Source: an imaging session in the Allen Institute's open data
# In deep visual cortex, the stimulus picks the cells and arousal sets their strength

For the first 54 minutes of this recording the mouse hardly took a step. Its pupil, however, kept widening abruptly and then slowly shrinking, typically once every 22 seconds. Half a millimetre down in its primary visual cortex, excitatory neurons rose and fell with each cycle, but which neurons did so depended on the screen. During a film, a dilation lifted one set of cells. During flashing spots it lifted another set and left the film cells quiet. On plain grey it lifted cells that gratings suppress.

Arousal in a seated animal changed the activity of the cells most devoted to each stimulus about threefold, although tuned responses to large gratings changed much less. When the mouse finally ran, in the last five minutes, running added comparatively little on average. All of this comes from one hour in one mouse, and the mechanisms offered below are interpretations.

## The circuit and the experiment

The cells lay 434 to 514 micrometres below the surface, a depth that normally corresponds to layer 5. Other work has established that pyramidal cells there collect input from the whole thickness of the cortex and send its results to other cortical areas, the thalamus and the midbrain. Their projection targets were not identified here.

The mouse, a four-month-old female from the Allen Institute's V1 Deep Dive project, made the calcium indicator GCaMP6s in its excitatory neurons. A two-photon microscope imaged six planes six times a second across a field about 400 micrometres wide. Many neurons showed in several planes, so 693 outlines amounted to about 415 distinct cells.

The mouse had no task. It saw five kinds of stimulus, each in two blocks: drifting gratings that filled the screen, the same gratings confined to a patch, sparse flashed spots, still photographs and a natural film. It also saw five minutes of grey.

Activity is given as a percentage of the fluorescence at the cell, after removing the signal of the neuropil, the surrounding mesh of axons and dendrites. Background light is strong at this depth, so the percentages are small, and a quiet cell reads about 1.5%. Pupil width, the measure of arousal, varied about 2.5-fold while the mouse sat. Unless stated otherwise, "small" and "large" pupil mean the lowest and highest thirds of that time.

## Each kind of stimulus has its own cells

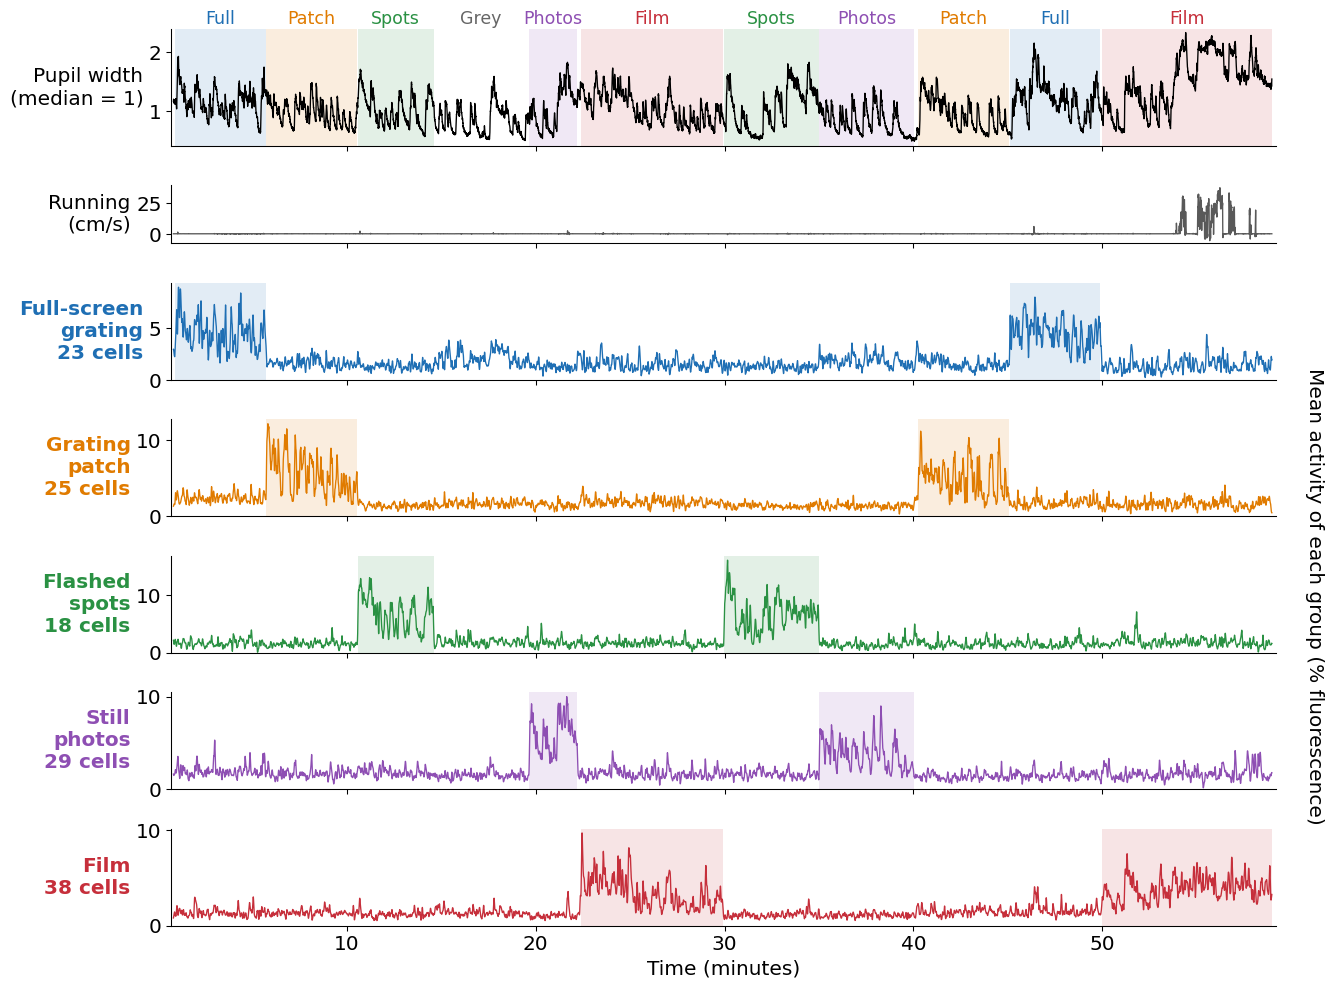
A third of the cells, 133 of 415, were clearly more active during one kind of stimulus than during any of the other four. Twenty-three favoured full-screen gratings, 25 the patch, 18 the spots, 29 the photographs and 38 the film. The groups in the figure are defined by the first block of each stimulus, so the second block, 15 to 44 minutes later, is an independent test.

In that test 89% of the cells kept their favourite. Four groups retained about 90 to 100% of their members. The photograph group retained 62%, although its second block held 118 pictures and its first only 12. Under its own stimulus each group ran 2.0 to 4.9 percentage points above its level on grey. Under the other stimuli it stayed near or below that level. Three seconds of population activity identified the kind of stimulus in the other block 93% of the time, where guessing gives 20%.

Drift of the microscope cannot explain this. When the stimulus changed, the incoming group switched on within about a second and the outgoing group faded within about two.

The groups are probably the extremes of a continuum and need not be separate cell types. Across all 415 cells only 61% kept the same favourite, against 21% by chance. A plausible mechanism is that the five stimuli differ in size, speed and contrast, and each carries a different minority of cells over threshold while shared inhibition holds down the rest.

## Enlarging a grating changes which cells answer

Even the two kinds of grating, identical except in extent, favoured different cells. Full-screen gratings drove 145 cells (35%) and the patch drove 77 (19%). Cells picked for their full-screen response gave 10.0% to their best grating on independent trials, and only 2.1% to the same grating in the patch. Cells picked for their patch response gave 5.8% to the patch and 2.9% to the full screen.

Responses to the patch were also less sharply tuned. On a scale of orientation selectivity from 0 to 1, cells driven by the full screen had a median of about 0.7, and cells driven by the patch 0.45. The 25 cells of the patch group were broader still, at about 0.3, although roughly half of them did distinguish directions. The two populations overlapped considerably. Fifty cells answered both stimuli, two-thirds of those driven by the patch and nearly twice the 27 expected by chance. Their two preferred orientations differed by a median of only about 15 degrees.

The patch cells probably experience surround suppression. Somatostatin interneurons prefer large gratings and are thought to supply this inhibition (earlier work summarised by Millman and colleagues, eLife, 2020). The full-screen cells may sum input over a wide area, or the patch may simply have missed their receptive fields. Fewer than 30 cells gave a mappable field, too few to decide.

## Arousal amplifies the group that is being driven

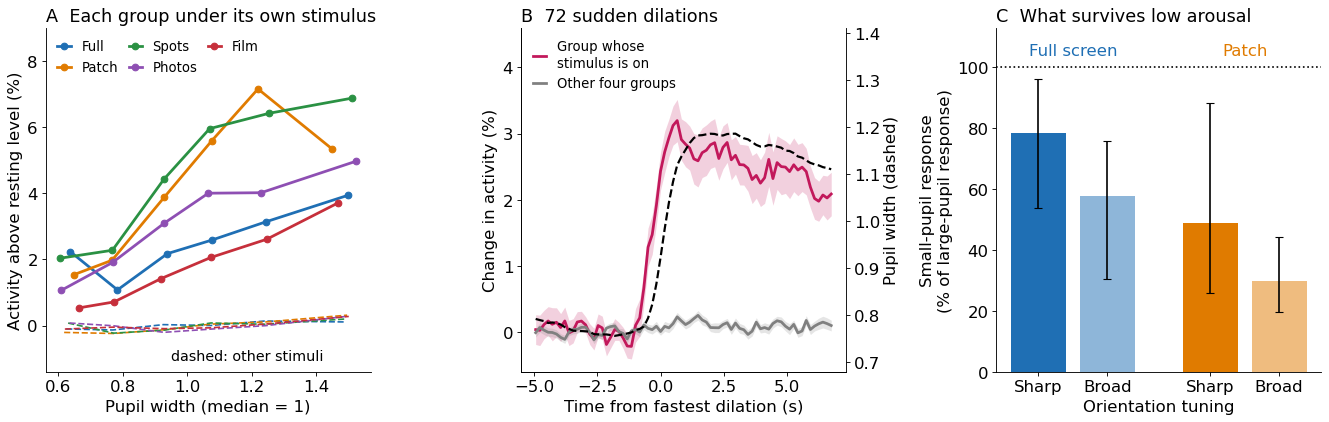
Under its own stimulus, a group stood on average 1.5 points above its resting level when the pupil was small and 4.9 points above it when the pupil was large (panel A). The increase appeared in all ten stimulus blocks and ranged from 1.9-fold to 5.9-fold. Group activity correlated with pupil width at 0.47 to 0.84, in every block beyond what time-shifted pupil records produced. Under the other stimuli, the same change in pupil raised the same cells by only about 0.2 points.

The change was fast. Across 72 sudden dilations, the driven group climbed from 1.6 to 4.3 points above rest within about two seconds, while the other four groups moved by 0.1 (panel B). The cells reached the midpoint of their rise about half a second before the pupil did (95% interval, 0.3 to 0.7 seconds), despite the slowness of the indicator.

That order argues against a purely optical account, in which a wider pupil just admits more light. Gaze did wander with arousal, but the 35 dilations with the least eye movement produced nearly the same rise, from 1.8 to 4.2. The opening of the eyelids differed by only about 3% between states. Movement of the brain or contamination from neuropil would not single out whichever cells matched the current stimulus.

The likely cause is neuromodulation, although whisking and other small movements, not measured here, may contribute. In other mice, noradrenergic axons in cortex become active about one second before the pupil widens, and cholinergic axons about half a second before (Reimer and colleagues, Nature Communications, 2016). Such a signal need not be targeted. If it makes many cells more excitable, only those already close to threshold will fire more, and calcium imaging would miss the silent change in the rest. Part of the gain could also be inherited from the thalamus.

## Responses to large gratings partly withstand low arousal

Low arousal did not scale every response down equally. With a small pupil, the 145 cells driven by full-screen gratings kept about 70% of their large-pupil response to their preferred gratings, although only about two dozen trials fell in that state. Cells driven by the patch kept about 40%.

Information about direction survived well. The population identified which of 12 full-screen directions was shown on 65% of small-pupil trials and 72% of large-pupil trials, where chance is 8%. The patch scored lower but lost about as little, at 46% and 53%.

Sharply tuned cells seemed to hold up better than broadly tuned ones, keeping 78% against 58% for the full screen and 49% against 30% for the patch (panel C). That difference is not secure. The uncertainty ranges overlap, and it did not consistently appear when tuning was judged on separate trials.

One guess is that a well-matched large grating drives a cell far past threshold in any state, whereas patch responses depend on recurrent excitation that arousal has to sustain. The eye also drifted as the pupil shrank, which could move a patch off a cell's receptive field but would matter little for a full screen.

## Suppressed cells are the group for an empty screen

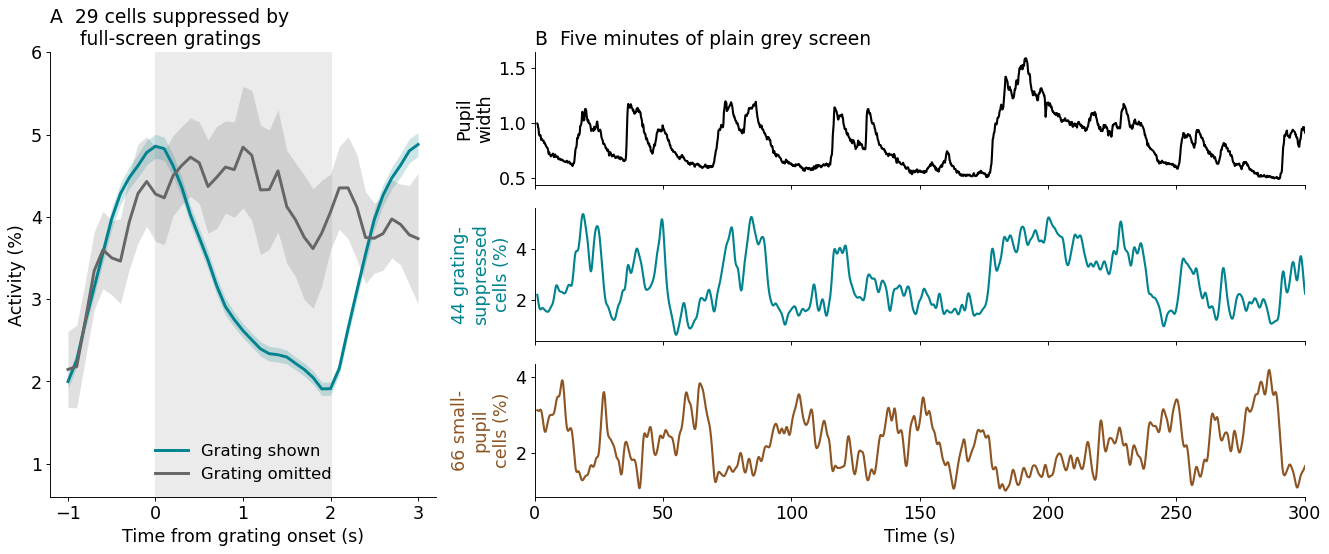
Gratings lowered the activity of 44 cells, 11% of the population. Full-screen gratings suppressed 29 and the patch 26, with 11 cells in common. The 29 fell throughout each two-second grating and recovered during the one-second gap (panel A). On the eight trials when the grating was omitted they stayed up, averaging 4.3% against 2.5% with a grating. Their activity is thus more than a brief rebound at the end of a stimulus. Five of them belong to the full-screen group above, probably because they were so active in the gaps.

These cells treated grey much as the other groups treated their favourite stimuli. During the five minutes of grey, which played no part in identifying them, their mean activity followed the pupil with a correlation of 0.85 (panel B). It rose from 1.9% with a small pupil to 4.4% in the 25 seconds or so with a large one, while all the other cells together went from 1.7% to 2.0%. About half of the 44 carried this rise, some very strongly. The film held the group near 2% even when the pupil was large. Sparse spots, which leave most of the screen grey, allowed it nearly 4%, but the far busier photographs allowed almost as much.

The group was thus most active in an alert mouse facing a blank screen, without being a simple gauge of emptiness. A steady excitation from arousal, opposed by inhibition that some stimuli recruit more than others, would produce this. Suppression by high-contrast gratings is well known in the cortex's VIP interneurons (Millman and colleagues, 2020), but here it occurs in cells labelled as excitatory. On grey, this tenth of the population supplied about a third of the summed increase among cells that rose with the pupil.

## One cell in six prefers low arousal

Over the seated part of the session, between a third and a half of the cells, depending on the test, became reliably more active as the pupil widened. Another 66 (16%) did the opposite. In single cells both links were weak, with correlations typically of 0.1 to 0.15 in size. On grey the small-pupil cells alternated with the suppressed cells, falling from 2.6% to 1.4% between small and large pupil (panel B, bottom). Only three cells belonged to both sets. The small-pupil cells were comparatively poor visual reporters: 24% followed the film reliably, against 59% of all cells.

Their preference was stable. Of 43 cells showing it in the first half of the session, 40 leaned the same way in the second. Sixty-five of the 66 kept it when the local neuropil signal was further discounted. In 61, fast fluctuations also grew when the pupil was small, as expected from more firing and not from a slow shift of focus.

The surrounding tissue changed state at the same times. On grey, slow waves in the neuropil, lasting one to ten seconds, were about 2.4 times larger with a small pupil than with a large one. The small-pupil cells may be recruited by such synchronous waves, or inhibited once arousal returns. Head-fixed mice often fall asleep during imaging and can do so with their eyes open (Turner and colleagues, eLife, 2020). The lowest state here may have included drowsiness or light sleep, but no electrical recording was made to tell.

## Running adds little on average to an already alert cortex

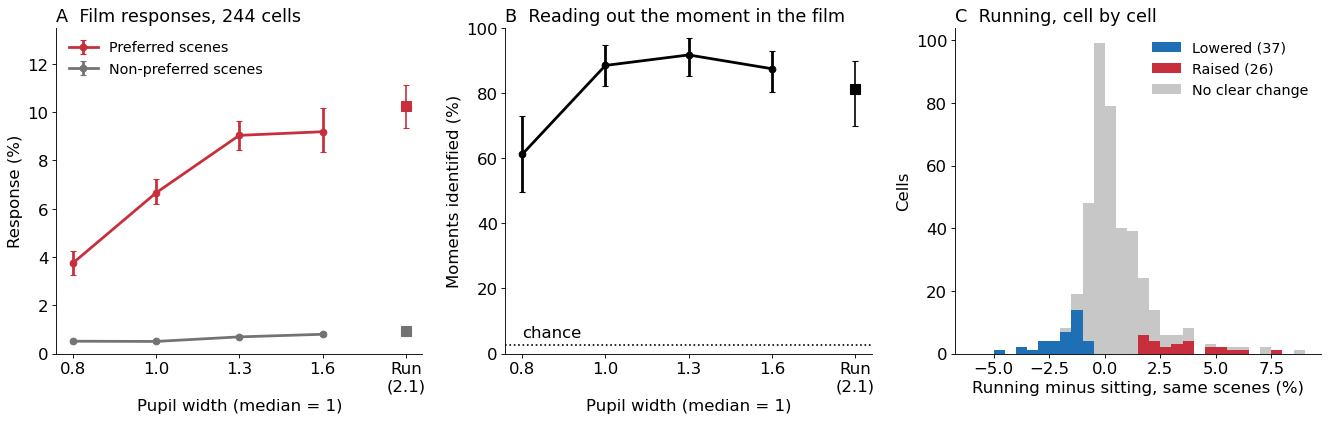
The mouse ran for about two minutes in total, at an average of 17 centimetres per second, all during the last film block. Because the film repeated, the cells met the same scenes in every state.

In 244 cells (59%), the response to the film was reproducible between the two blocks. Their response to preferred scenes grew from 3.7% with the narrowest pupils to 9.0% with moderately wide ones. It levelled off at 9.2% with the widest seated pupils, which came mostly in the pauses between and after runs (panel A). During running it was 10.3%. Most of the range was thus covered without the mouse moving. On matched scenes, running raised these cells' average activity by 15 to 20% over alert sitting, whereas alert sitting had roughly doubled it over sitting with a small pupil.

Information levelled off sooner still. One second of population activity located the moment in the two-minute film, to within a second, 61% of the time with the narrowest pupils and 87 to 92% of the time in the other seated states (panel B). Running gave 81%, no improvement, perhaps because gaze shifted.

Individual cells went both ways (panel C). Compared with sitting through the same scenes, running clearly raised 26 cells, by 3.4 points on average, and lowered 37, by 1.8 points. Equivalent stretches of earlier, seated repeats produced at most a handful of such cells. Nineteen of the 37 lowered cells were small-pupil cells. Even against alert sitting alone, about 10 cells were clearly raised and 15 lowered, although these counts depend strongly on the strictness of the test. The small average therefore hides opposite changes in a minority of cells.

Running probably engages much the same modulatory systems as a seated dilation, and those may already have done most of their work. Because the running came in one late episode, its remaining effect cannot be separated from the still wider pupil, changes of gaze or elapsed time.

## The groups are intermingled, but patch responses vary with position and depth

Neighbouring cells were no more alike than distant ones. Among cells with a stable favourite stimulus, pairs 25 to 100 micrometres apart shared it 22% of the time, and so did pairs more than 200 micrometres apart. Preferred orientations differed by about 45 degrees at both distances, the value for random mixing. With the shared neuropil signal removed, trial-to-trial fluctuations correlated at about 0.01 at both. Weak local clustering of tuning has been reported in mouse visual cortex (Ringach and colleagues, Nature Communications, 2016). Clustering at the finest scale would be missed here, because very close cells share light.

The patch nevertheless drove one side of the field more than the other: 31% of cells in one outer third, against 12% in the opposite third. The full screen showed no reliable gradient. Visual cortex maps the visual field across its surface, so the patch was probably better centred on the receptive fields of one side.

Depth mattered independently of this. The patch drove 28% of cells in the upper three planes, at 434 to 466 micrometres, but only 5% in the lower three. Full-screen responses thinned less steeply, from 43% to 22%. Deeper cells gave weaker signals, but that explains only part of either decline. With signal quality matched, the patch drove 25% above and 7% below, while the full screen drove 38% and 25%. The deeper cells may need input from a larger part of the visual field, but this rests on few cells and approximate depths.

Since the groups share the same small volume, they presumably share the same supply of neuromodulators. Their differences most likely lie in their synaptic inputs. On that reading, a target of this layer could learn what kind of scene is present from which cells are firing, and how alert the animal is from how strongly they fire.

